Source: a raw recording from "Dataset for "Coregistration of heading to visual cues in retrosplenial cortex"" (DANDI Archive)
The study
The authors ask how retrosplenial cortex aligns the sense of heading with visual landmarks. Awake mice are head-fixed under a two-photon microscope inside a round, air-floated chamber with visual cues on its wall, and heading relative to the wall is varied. Across the collection, local excitatory neurons or incoming axons are imaged.

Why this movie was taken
It is one of many such recordings, not selected for what it shows. A motor turns the chamber (wall and floor) around female mouse SKKS089; the wall has one black cue on a noise pattern. This is the first rotation block, lit according to the protocol. Excitatory neurons in retrosplenial cortex express GCaMP6s (TITL-GCaMP6s, Slc17a7-Cre; brighter when calcium rises with firing). One fluorescence panel, 1.36 µm per pixel, 150 frames about 0.4 s apart (0-59.6 s; timing assumes the paper's 10 frames/s, whereas the file states about 20). Heading starts at 191°; full turns end at 10.3, 20.7, 31.1, 41.9 and 52.2 s. Cue position was not recorded. Each frame averages four raw frames from a central crop; sideways motion was corrected, focus shifts remain, bleaching is uncorrected, smoothing is light and contrast fixed. The view may be rotated or mirrored.

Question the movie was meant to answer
Does the activity of individual cells vary with heading relative to the chamber, and is any such relation repeated across turns?

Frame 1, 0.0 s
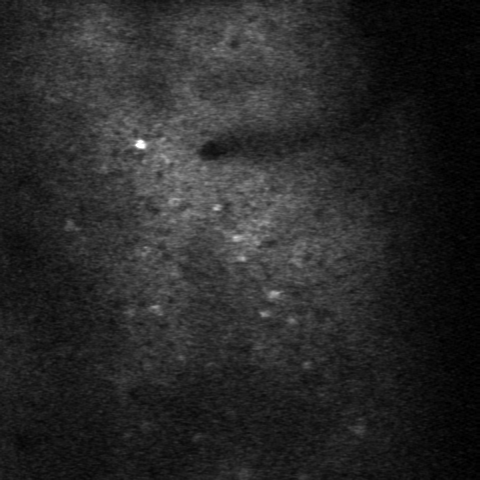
Excitatory neurons of the retrosplenial cortex lie here within a dense neuropil of their own dendrites and axons, all carrying GCaMP6s, so a cell brightens when a burst of spikes lets calcium in. From other work, this area combines visual input with head-direction signals from the anterior thalamus, and some of its neurons fire preferentially at particular headings. Because the head is fixed, turning the chamber moves wall and floor around the mouse without turning its head, so vestibular rotation signals should be largely absent; wall landmarks, floor movement and the animal's own stepping remain possible drivers. Each turn takes about 10 s, roughly 35° per second, and GCaMP6s fades over a second or more, so even a sharply tuned cell would glow over tens of degrees and lag its true preferred heading.

At 191°, most of the population is near baseline: diffuse neuropil signal dominates, with about a dozen modestly bright somata or bits of process. One compact cell far outshines the rest, but a single frame cannot separate firing from strong expression or a sick, calcium-loaded cell. The dark, elongated gap is probably a blood vessel and its shadow. Heading tuning cannot be judged until cells are followed across turns.

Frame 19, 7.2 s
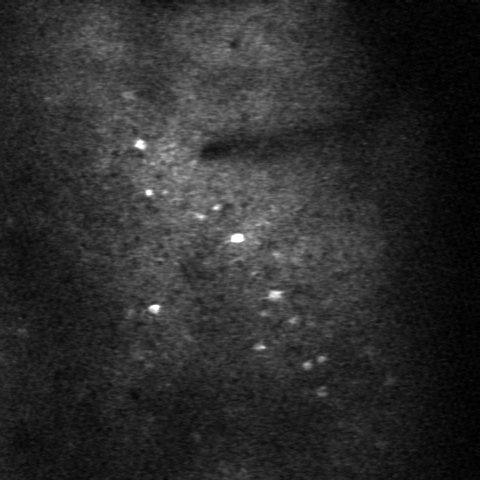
Individual excitatory neurons now fire at different moments as the chamber completes roughly 240° of its first turn, rather than the population rising together. The lower-left neuron builds up from about 2.4 s. The central one is only modestly bright until 3.6 s, then jumps at 4.0 s, near 140°, and stays intense, probably because spiking continues, although display clipping and slow GCaMP6s decay could hide a decline. A small cell below the bright upper-left one is barely visible until about 5.6 s, then climbs to intense between 6.0 and 6.8 s, near 200–225°, as expected of a burst. One lower neuron moves the other way, dimming by 7.2 s, while its neighbour dips midway and recovers.

The surrounding neuropil shows no matching surge and its fine texture does not change, which argues against both a purely global arousal change and a shift of the imaged plane. The steadily bright upper-left cell shows no clear heading dependence so far. Staggered onsets fit heading-related input, but stepping or spontaneous bursts fit equally well until the next turn tests repetition.

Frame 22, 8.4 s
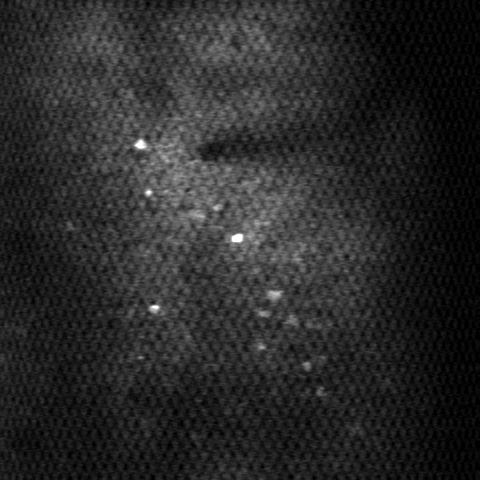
The population mostly holds or eases off as the chamber passes from about 240° to 290° of its first turn, and no strong new burst joins in. The central neuron stays intense, so it has now been bright for more than 4 s, over about 150° of rotation. Continued spiking is likely, since a single brief burst should be fading by now, but clipping hides whether it is declining.

The lower-left neuron falls gradually, as expected when firing slows and GCaMP6s is cleared. The small cell below the steady upper-left one dips at 8.0 s but is already recovering at 8.4 s, so it probably paused only briefly. In the small pair between the vessel and the central neuron, both members weaken at 7.6 s, but by no more than they vary from frame to frame, so this step says little about their firing; the neuropil texture before the lattice interference is unchanged, which gives no support to a focus shift.

Several faint lower cells also look weaker at 8.4 s, but lattice-like interference makes those changes unreliable. Heading tuning remains untested until the next turn.

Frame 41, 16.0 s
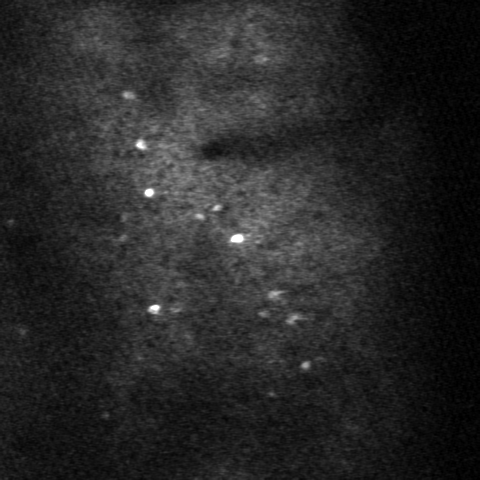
The chamber is now about 185° into its second turn, and neurons still change at different times. A cell above the steady upper-left one, faint at 8.4 s, strengthens by 12.0 s, peaks near 14.4 s and is dimmer at 16.0 s. That rise over a few seconds suits a spike burst with slow calcium clearance, at roughly 70° to 140° into the turn.

The central neuron has stayed intense through more than a full turn, so its firing is not confined to one heading. Its bright core shrinks between about 10.4 and 13.6 s, then expands again at 14.0 s, near 125°, close to the phase of its first jump. The lower-left neuron strengthens in the same step and several lower cells follow by 14.8 s, so this hint of repetition could come from drive shared by the group.

The small cell below the steady one recovers by 9.6 s, so its earlier dimming was brief. The upper-left and lower-left neurons sink together to a low at 9.6 s and then recover, while the central neuron holds, the small cell rises and the neuropil texture is unchanged. That is better explained by different firing in different cells than by focus. Heading tuning remains unproven.

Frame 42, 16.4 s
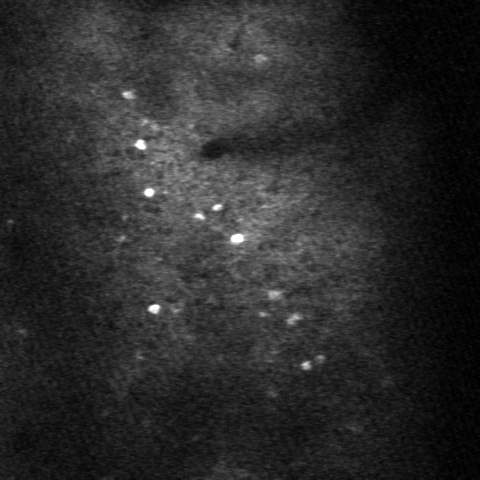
The two small cells between the vessel and the central neuron probably fire as the chamber reaches about 195° of its second turn. They brighten together within 0.4 s, the member nearer the central neuron by somewhat less than half and its partner by about half, which GCaMP6s is fast enough to report after a burst. Both were already visible, and both had begun to strengthen one frame earlier.

A shift in depth is a weaker explanation. The fine texture of the neuropil, including the dark outlines of unlabelled or silent cell bodies, matches its usual appearance, the vessel's outline barely changes, and most of the bright cells hold. A neighbour also appears beside the lowest bright cell, while a few faint patches elsewhere fade, so the change is not a uniform gain in signal.

The joint onset suggests that the pair shares an input, or that stepping or arousal briefly reached both; behaviour is not visible here. The central neuron stays intense, adding no heading information.

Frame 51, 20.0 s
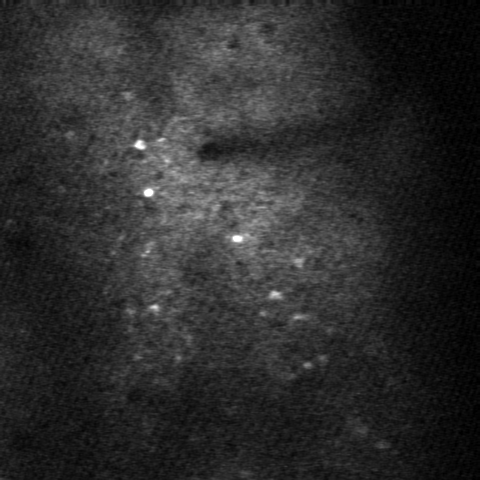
Several neurons probably wind down their firing as the chamber goes from about 195° to 335° of its second turn, and they do so at different rates. In the small pair, one member is faint by 17.6–18.0 s while its partner fades more gradually and is lost by 20.0 s. The cell above the steady upper-left one also declines over several seconds, and the lower-left neuron dims mainly after 17.2 s. Such staggered, graded decay suits GCaMP6s clearing calcium after bursts, and supports real firing in the pair.

At 20.0 s the tissue itself probably begins to move in depth. The neuropil texture departs from its usual pattern, faint structures appear beside the steady cell and at scattered sites below, and the central neuron changes shape. The central neuron's weakening in this frame is therefore not secure evidence of reduced firing.

The pair gives no sign of heading repetition so far: the member nearer the central neuron was still strengthening at about 320–350° of turn one, but is disappearing at the same phase of turn two.

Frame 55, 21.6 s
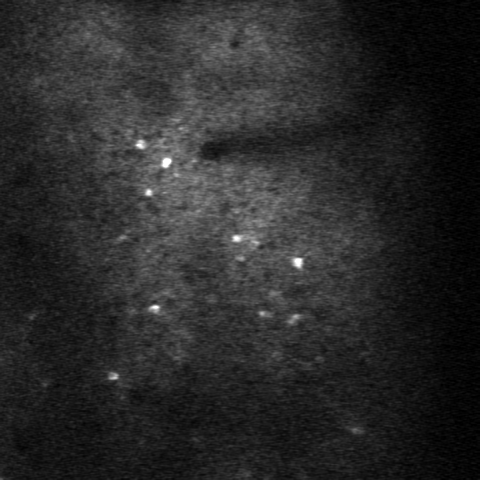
Two neurons probably fire strong bursts as the chamber finishes its second turn and enters the third. One, beyond the central neuron on the side away from the steady upper-left cell, goes from a faint patch to intense within 0.4 s, and its proximal dendrites light up with the soma. The other, between the steady cell and the vessel, builds over about 0.8 s. By 21.6 s the first cell's dendrites have faded and its soma has shrunk, as expected if thin dendrites clear calcium faster than the soma. A third cell, far below, emerges more slowly from 20.8 s.

Focus is also moving. The central neuron collapses into a diffuse patch by 20.4 s, too fast for GCaMP6s decay, and is compact again by 21.6 s; the "steady" cell dips and recovers too. Refocusing may therefore exaggerate the new onsets. Both bursts start about 350° into the turn, so the end of turn three will test whether they repeat.

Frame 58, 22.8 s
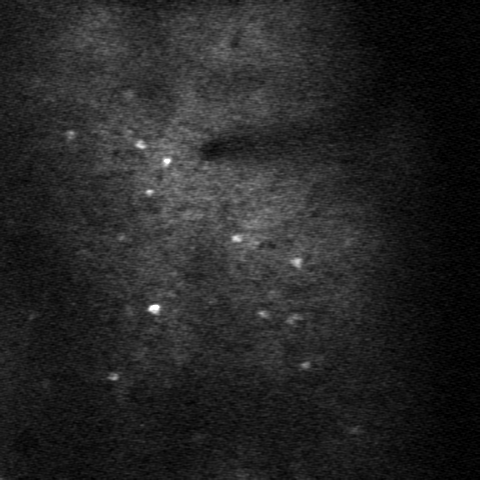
The two neurons that burst around the turn boundary are now probably falling quiet, while others take over as the chamber moves from about 35° to 80° of its third turn. The burst cell beyond the central neuron dims steadily over 1.2 s, and the one beside the vessel fades more gradually, as expected when spiking stops and GCaMP6s clears. Their bursts therefore look brief, unlike the central neuron's long activity.

Over the same interval, the brighter lower-left neuron intensifies mostly by 22.0 s and holds, suggesting a new burst with continued firing. A cell outward from the steady upper-left one emerges more slowly. A neuron far below the burst cell also brightens, but it was bright before the tissue moved and vanished during that movement, so part of its return is probably refocusing. The upper-left cell and the one below it weaken steadily while the neuropil texture is already close to normal, so reduced firing is the likelier cause. Opposing changes argue against a single brightness or arousal shift.

If this is the lower-left neuron that rose from 2.4 s (about 90° into turn one), its onset now comes earlier in the turn, which is weak evidence for repeated heading tuning.

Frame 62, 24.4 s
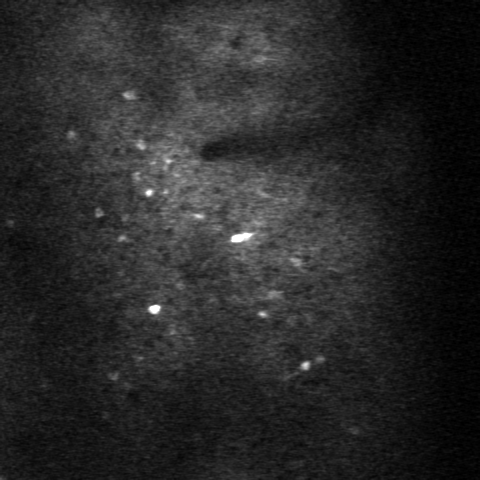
Several neurons, led by the central one, probably start bursts as the chamber passes roughly 95–130° of its third turn. The central neuron is modest until 23.2 s, an adjoining process or second cell lights up beside it at 23.6 s, and by 24.0 s the two form one intense body. The central neuron's earlier gains came near 140° in turn one and 125° in turn two, so this is the best hint yet of activity repeating with heading, although its prolonged brightness argues against narrow tuning.

The cell above the upper-left one also re-emerges, clearest at 24.4 s; if it is the one seen in turn two, its phase roughly matches. The small cell below the upper-left one recovers at 24.0 s, faint cells outward from it appear, and a neuron far below brightens steadily, showing a thin process by 24.4 s. The upper-left cell instead falls to less than half its starting contrast by 23.6 s, so it is no longer steadily bright, and the two turn-boundary burst cells keep fading as GCaMP6s clears.

The neuropil texture is stable across these onsets, so refocusing is a weak explanation for them, but shared drive such as stepping or a passing landmark is not excluded.

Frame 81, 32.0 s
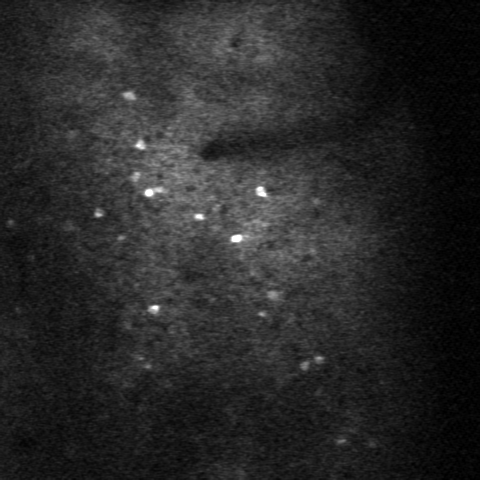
The two neurons that burst around the previous turn boundary stay quiet as turn three ends and turn four begins. Neither lights up again at 30.8 or 32.0 s, when slow GCaMP6s decay should have kept a similar burst visible, and the neuropil texture is unchanged, so the repeat test fails for them.

Instead, a different cell probably bursts: a two-lobed body between the vessel and the central neuron, dark through the first two turns. It strengthens slowly from about 26.8 s and jumps at 30.0 s, near 330°. It lies on the vessel side of the small pair and is not part of it. Of that pair, the member farther from the central neuron is active for much of 24.8–32.0 s while its partner stays weak, so the two no longer act together.

The process or cell joined to the central neuron fades between 28.0 and 30.0 s while the main soma stays intense, so they may be separate cells, or a dendrite is clearing calcium sooner. Two cells outward from the upper-left one glow between about 24 and 32 s, and the upper-left cell recovers by 30.4 s. The lower-left neuron declines over seconds before partly recovering at 31.6 s. Such scattered timing fits stepping or spontaneous activity as well as heading.

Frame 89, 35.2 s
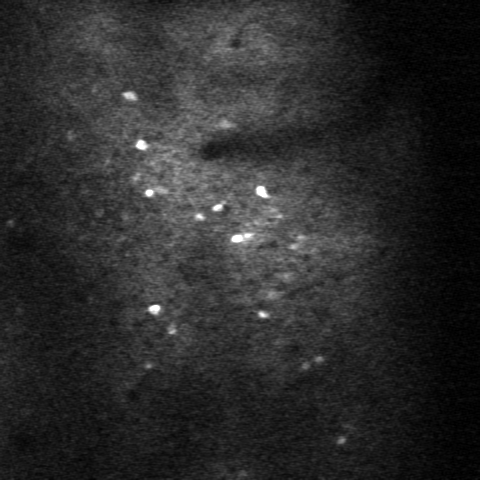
Several neurons probably start a new burst together as the chamber passes about 100–135° of its fourth turn, after two quieter seconds. Between 34.0 and 34.8 s the central neuron strengthens and its adjoining process or second cell relights, while the lower-left neuron intensifies and a faint cell emerges at the vessel's edge. By 35.2 s the member of the small pair nearer the central neuron has jumped from faint to intense, a lower neuron has brightened, a cell just below the lower-left one has appeared, and the upper-left cell has swollen from a small core to full intensity.

The central neuron and its partner also lit up at about 95–120° in turn three, and the central neuron rose at similar phases in turns one and two. This strengthens the case for repetition after the last setback, although broad, persistent firing still argues against narrow tuning.

The neuropil texture and the vessel's outline barely change, so simple refocusing is a weaker explanation. Yet such a cluster of onsets could equally reflect stepping, or a landmark passing, rather than individual heading preferences. Meanwhile a small cell outward from the upper-left one fades over seconds, consistent with calcium clearance.

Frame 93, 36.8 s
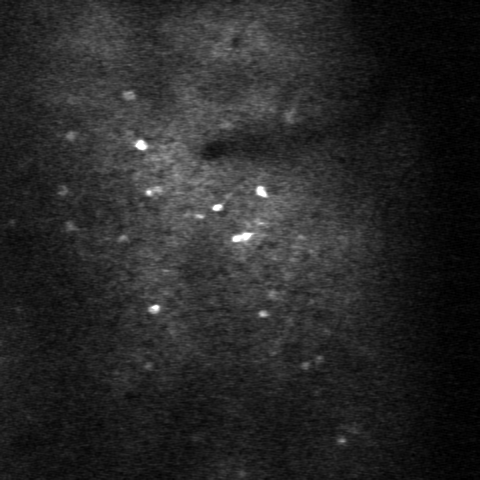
The cluster of bursts that began around 100–135° of this turn is now probably splitting up, as some neurons keep firing and others fall quiet between about 135° and 185°. The partner joined to the central neuron keeps strengthening and matches the main body by 36.0–36.4 s, while the main body does not grow with it. This favours two separate cells, though a dendrite would look similar if it filled with calcium separately. The partner's onset, at about 120° here and 105° in turn three, repeats fairly well, although its peak comes later.

In the small pair between the vessel and the central neuron, one member strengthens around 36.0 s and shows a thin process, probably a dendrite, while its neighbour fades by 36.8 s. The cell above the upper-left one and a lower neuron also dim, consistent with GCaMP6s clearing, and the small cell below the upper-left one weakens. The upper-left and lower-left cells stay intense.

Faint cells emerge along the outer left and beyond the vessel. The neuropil texture stays near its usual pattern, so a depth shift is not needed to explain them, though weak cells like these are the easiest to misjudge.

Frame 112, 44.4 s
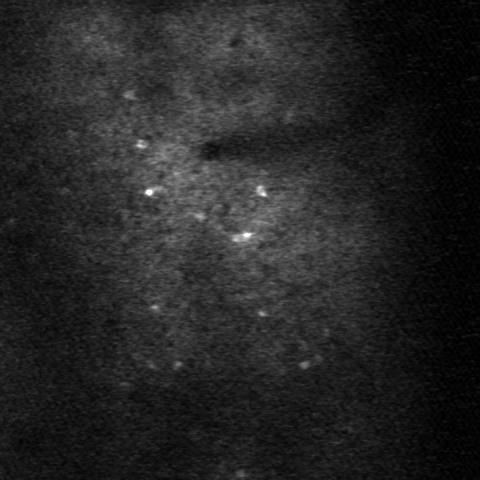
Many neurons probably wind down their firing as turn four ends and turn five reaches about 95°, but on staggered schedules. The upper-left cell fades between 37.6 and 39.6 s and stays dim, its second long lull after the one that began in turn three. The lower-left neuron fades by about 39.2 s. In the small pair, the brighter member declines over several seconds and is lost, while its neighbour peaks near 40.0 s before fading, as expected when spiking stops and GCaMP6s clears.

The central neuron and its partner stay intense until about 42.0 s. The main body then dims more than its partner, further support for two separate cells. Similar lulls preceded their rises in turns three and four, so the next 50° offers a good repeat test.

The cell below the upper-left one instead brightens by 37.6 s and largely persists, and a lower cell slowly emerges from about 41 s, arguing against bleaching or uniform defocus. The neuropil texture is also stable apart from lattice interference around 42–43 s. Shared arousal or stepping could still drive the broad decline.

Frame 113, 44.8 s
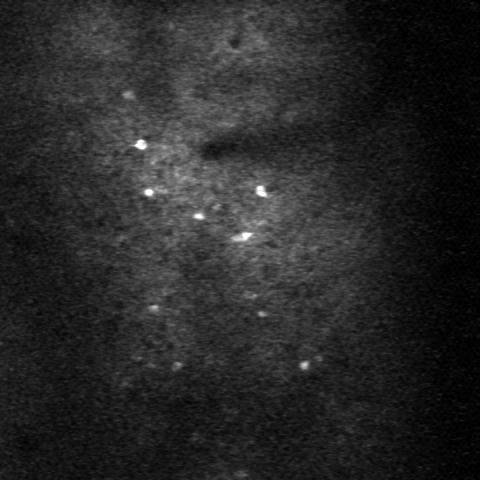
Several neurons probably start a burst together as the chamber passes about 95–110° of its fifth turn, ending the lull. Within 0.4 s the upper-left cell goes from a faint, ring-like soma to intense with a thin process. A small cell between it and the central group doubles in contrast. The two-lobed body nearer the vessel strengthens clearly, a neuron far below doubles, and the cell at the vessel's edge reappears faintly. The central neuron's partner strengthens a little, but the main central soma hardly changes. GCaMP6s can rise this fast.

This passes the repeat test for the group, since similar onsets came at about 95–130° in turn three and 100–135° in turn four. Some members repeat too: the upper-left cell and the vessel-edge cell also joined in turn four, whereas the main central soma, a member before, does not join now.

The neuropil texture matches that of the frame before, so a depth shift is unlikely to have produced these onsets. A passing landmark, stepping or arousal could drive such synchrony as well as heading could.

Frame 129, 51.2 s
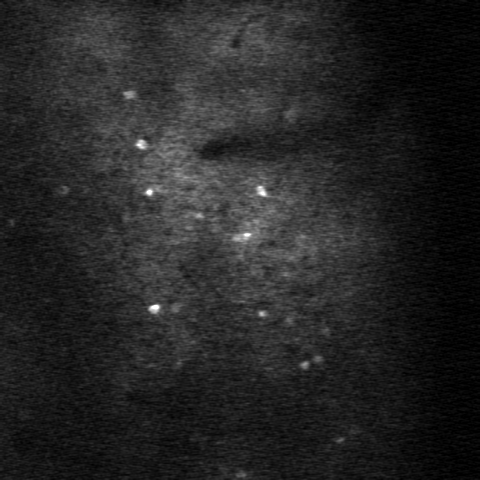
The burst that began near 100° of turn five is probably breaking up, with one neuron firing on while others quieten. The lower-left neuron strengthens at 45.6 s (about 135°), is intense by 48.0 s and still bright at 51.2 s (330°), so spiking probably continues. If it is the same cell throughout, it has risen in the first half of every turn, at onsets spread between roughly 20° and 135°. That is a good single-cell hint of repetition, but the phase is loose and its fade came earlier in turns two and four.

A lower neuron that had been building slowly jumps at 45.2 s (120°) and then falls by half over about 3–4 s, a clean example of a burst followed by GCaMP6s clearance. The small cell between the upper-left cell and the central group holds until 48.0 s, then drops to around 60% of its brightness. Another lower neuron appears only briefly, around 46.8–48.0 s.

The vessel-side and central bodies weaken toward 51.2 s, the upper-left cell only slightly. Reduced shared drive could explain that dimming; the lower-left neuron's persistence and the unchanged neuropil texture argue against a general loss of signal.

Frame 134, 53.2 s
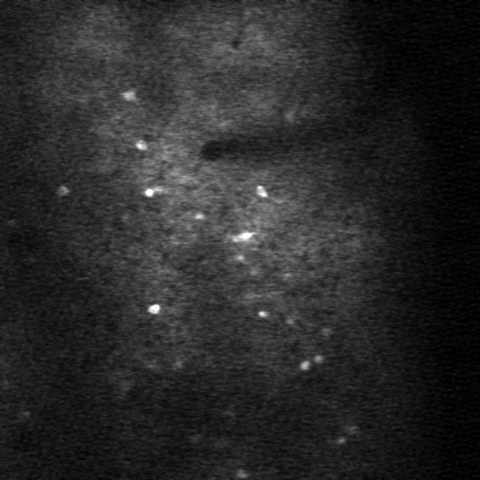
Two neurons probably begin to fire as the chamber ends turn five and moves about 40° into turn six. The partner beside the central soma strengthens from 52.4 to 53.2 s, while the two-lobed body nearer the vessel fluctuates and the main central soma stays dim, so this is not a shared surge. Its onset near 10° falls well before the 105–120° seen in turns three and four, which loosens the claimed repetition. A small cell just beyond it jumps from near background at 52.4 s and is fading by 53.2 s, as a brief burst followed by GCaMP6s clearance would.

The lower-left neuron stays intense, now through about 250° of rotation. Its sustained spiking, or display clipping, argues against narrow tuning despite its early-turn rises.

The outer-left cell fills in, and a process emerges beside the cell below the upper-left one at 53.2 s. The neuropil texture and vessel outline stay the same, so these arrivals are more likely activity than depth movement. The small cell inward from the upper-left one brightens at 52.0 s and loses half its rise in the next frame, too fast for a normal GCaMP6s decay, so I do not count it as a burst.

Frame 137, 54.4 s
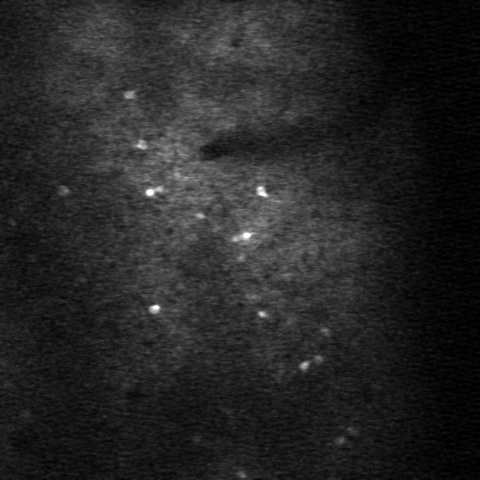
The population mostly eases off as the chamber passes from about 40° to 85° of turn six, with no clear new burst. The upper-left cell and the one above it weaken together, and the small cell just beyond the central pair keeps fading, all as expected when spike rates fall and GCaMP6s clears. The partner beside the central soma holds its core, having strengthened in the last second, while the main soma stays dim; the two-lobed body nearer the vessel strengthens slightly.

The neuropil texture and the vessel's outline are unchanged over this second, so the easing is more likely a drop in firing than defocus.

The process beside the cell below the upper-left one persists and becomes more compact, so it may be a neighbouring soma rather than a dendrite. The lower-left neuron stays bright with a slight dip, again showing no narrow heading preference. The phase where group bursts clustered, about 95–135°, comes next.

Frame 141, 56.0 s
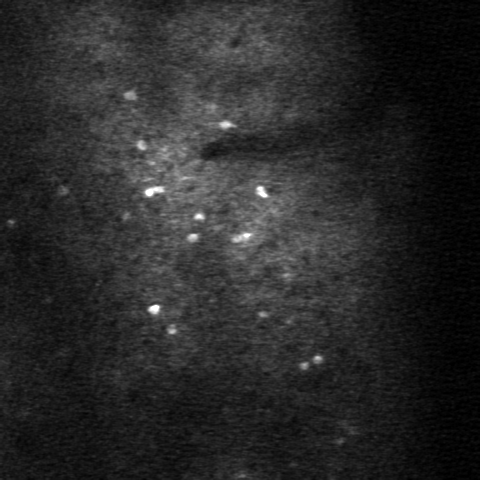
Several neurons start firing together as the chamber passes about 85–135° of turn six, while the central pair largely sits this burst out. A cell at the vessel's edge appears at 54.8 s (about 100°) and strengthens to 56.0 s. If it is the one that emerged near 108° in turns four and five, its onset has now recurred within about 10° on three successive turns, though it was silent at this phase earlier. A cell just below the lower-left neuron emerges at 54.8–55.2 s, as one did near 120° in turn four. The neighbour of the cell below the upper-left one brightens sharply by 55.2 s. The small cell between the upper-left cell and the central group brightens mainly at 56.0 s, echoing its turn-five onset, and a new neighbour rises from near background after 55.2 s.

The partner beside the central soma weakens by 56.0 s, and the upper-left cell brightens only briefly at 55.2 s. Group onsets therefore recur at this phase for a fourth turn, with some repeated and some changing members. A passing landmark, position-locked stepping or weak heading input could all produce that. The neuropil texture does not change, so refocusing is an unlikely cause.

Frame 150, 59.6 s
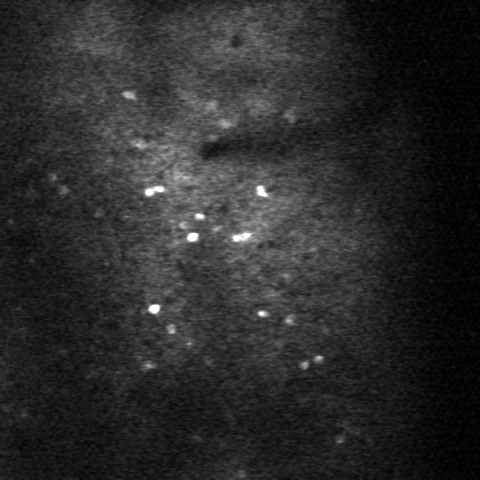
One small neuron probably fires strongly and keeps firing as the chamber passes from about 135° to 245° of turn six. This is the neighbour of the small cell between the upper-left cell and the central group; it reaches full intensity by 57.2 s and holds it to the end. That suits sustained spiking, though display clipping would hide a decline. The small cell itself remains bright near 245°, whereas in turn five it had partly faded by that phase, so its timing repeats only loosely.

The vessel-edge cell fades after 56.8 s, as it did at this phase in turn four, and the upper-left cell fades after 57.2 s. The main central soma regains intensity at 59.2 s, so both lobes are bright again, and several lower cells strengthen then; the neuropil texture is stable, which favours firing over refocusing. The process beside the cell below the upper-left one dims and returns as a compact body at 59.6 s, again suggesting a neighbouring soma.

The lower-left neuron has now stayed bright for more than a full turn, which undercuts my turn-five hint of heading repetition. Over six turns no single cell shows secure, repeatable tuning, but the group's onsets have gathered at one phase of the last four turns.

